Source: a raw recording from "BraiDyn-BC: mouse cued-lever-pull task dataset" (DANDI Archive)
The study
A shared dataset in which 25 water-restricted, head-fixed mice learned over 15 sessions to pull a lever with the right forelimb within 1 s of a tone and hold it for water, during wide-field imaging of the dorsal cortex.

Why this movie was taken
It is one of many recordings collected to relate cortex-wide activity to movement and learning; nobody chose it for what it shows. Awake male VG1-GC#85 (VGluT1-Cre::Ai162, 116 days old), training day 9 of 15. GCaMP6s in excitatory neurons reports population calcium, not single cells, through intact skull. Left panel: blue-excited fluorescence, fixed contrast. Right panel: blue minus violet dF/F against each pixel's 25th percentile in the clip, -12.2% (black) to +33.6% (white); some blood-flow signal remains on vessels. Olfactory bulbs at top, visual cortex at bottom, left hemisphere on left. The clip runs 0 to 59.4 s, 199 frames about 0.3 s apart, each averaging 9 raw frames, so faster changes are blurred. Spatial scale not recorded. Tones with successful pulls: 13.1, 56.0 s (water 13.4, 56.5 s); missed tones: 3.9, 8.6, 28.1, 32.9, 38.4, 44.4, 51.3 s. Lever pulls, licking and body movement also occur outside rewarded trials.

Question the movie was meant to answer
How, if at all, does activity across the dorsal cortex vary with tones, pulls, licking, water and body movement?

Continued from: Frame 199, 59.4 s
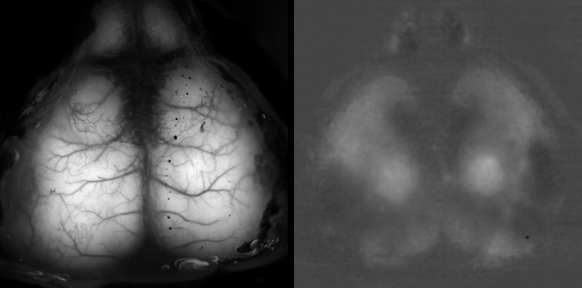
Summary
The excitatory cortex worked as coupled bilateral networks that repeatedly switched between broad activation, regional states and near-global troughs, several seconds apart. Its most reproducible regional state was a pair of limb/trunk somatosensory foci that formed when the lever was pulled (0, 13.3, 18.5, 23.1, 34.5, 40.1, 47.3 and 56.5 s), rewarded or not; only the brief 21.4 s pull lacked a separate focus. Lateral, mainly barrel, and frontal areas led broad activations at 13.2, 28.8, 33.6, 38.7 and 54.3 s. An anterolateral face/forelimb band followed some bouts (1.5–3.6, 16.2, 26.7 and 59.4 s) or stood alone (8.4 s). Deep troughs came near 10.2, 20.7, 27.9, 37.8, 53.4 and 56.1 s. Other waves favoured posterior cortex, with frontal cortex low (47.4 s), or the right barrel region (31.2 s).

Callosal and thalamic coupling probably keeps the hemispheres aligned, while movement and arousal probably help select areas. Slow GCaMP6s decay smooths these transitions, and blood-flow residue may deepen troughs.

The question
Pulls: clearly. Limb/trunk activity above the cortical mean tracked the lever, lagging by 0.3–0.6 s (r about 0.63), and the same foci tracked pulls in this mouse on day 15. The foci were bilateral, with at most a modest left excess. In one other mouse pulling went with activity across the whole dorsal cortex, so the focality may not be general.
Licking: little by itself. Lick contacts without a pull raised no clear area, and the band usually appeared while the lick sensor was silent.
Water: not separable from pulling with two trials; unrewarded pulls gave the same foci.
Tones: uncertain. Activity rose by about 10% within a second of troughs at the missed 28.1, 32.9 and 38.4 s tones, but licking began just before the last, activity fell after 8.6 s, little followed 44.4 s, and a 9% rebound at 53.4 s needed no tone.
Body movement: cortex-wide activity was higher in two-second bins with more movement (r about 0.5), and it was low around the stillest periods (10–12, 16–18, 20–22 s), but troughs at 53.4 and 55.8 s came despite movement.

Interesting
1. Limb/trunk cortex stays active while barrel cortex sits low during most pulls and holds (0, 15.6, 24.9 and 58.2 s). This could mark holding without whisking, or local inhibition. The pattern and its tie to the lever are fairly certain, the cause of the barrel dip is not. Whisker video aligned to many pulls, then silencing inhibitory neurons, would test it.

2. Right barrel-region cortex fires strongly with a right medial frontal focus at 31.2 s, without a matching left burst, pull or lick. This could reflect left whisker contact engaging sensory and motor partners, or a spontaneous burst. The asymmetry is clear; the cause is a guess. Face video and whisker stimulation or trimming would help.

3. The face/forelimb band appears after pulling and licking have stopped, or with neither. It could mark chewing, grooming, paw withdrawal or an internal state. That the lick sensor was usually silent is fairly certain; the cause is a guess. Paw, jaw and nose video would test it. The olfactory bulbs vary almost independently of cortex (r about 0.1), which respiration recording and a calcium-independent fluorophore would help explain.

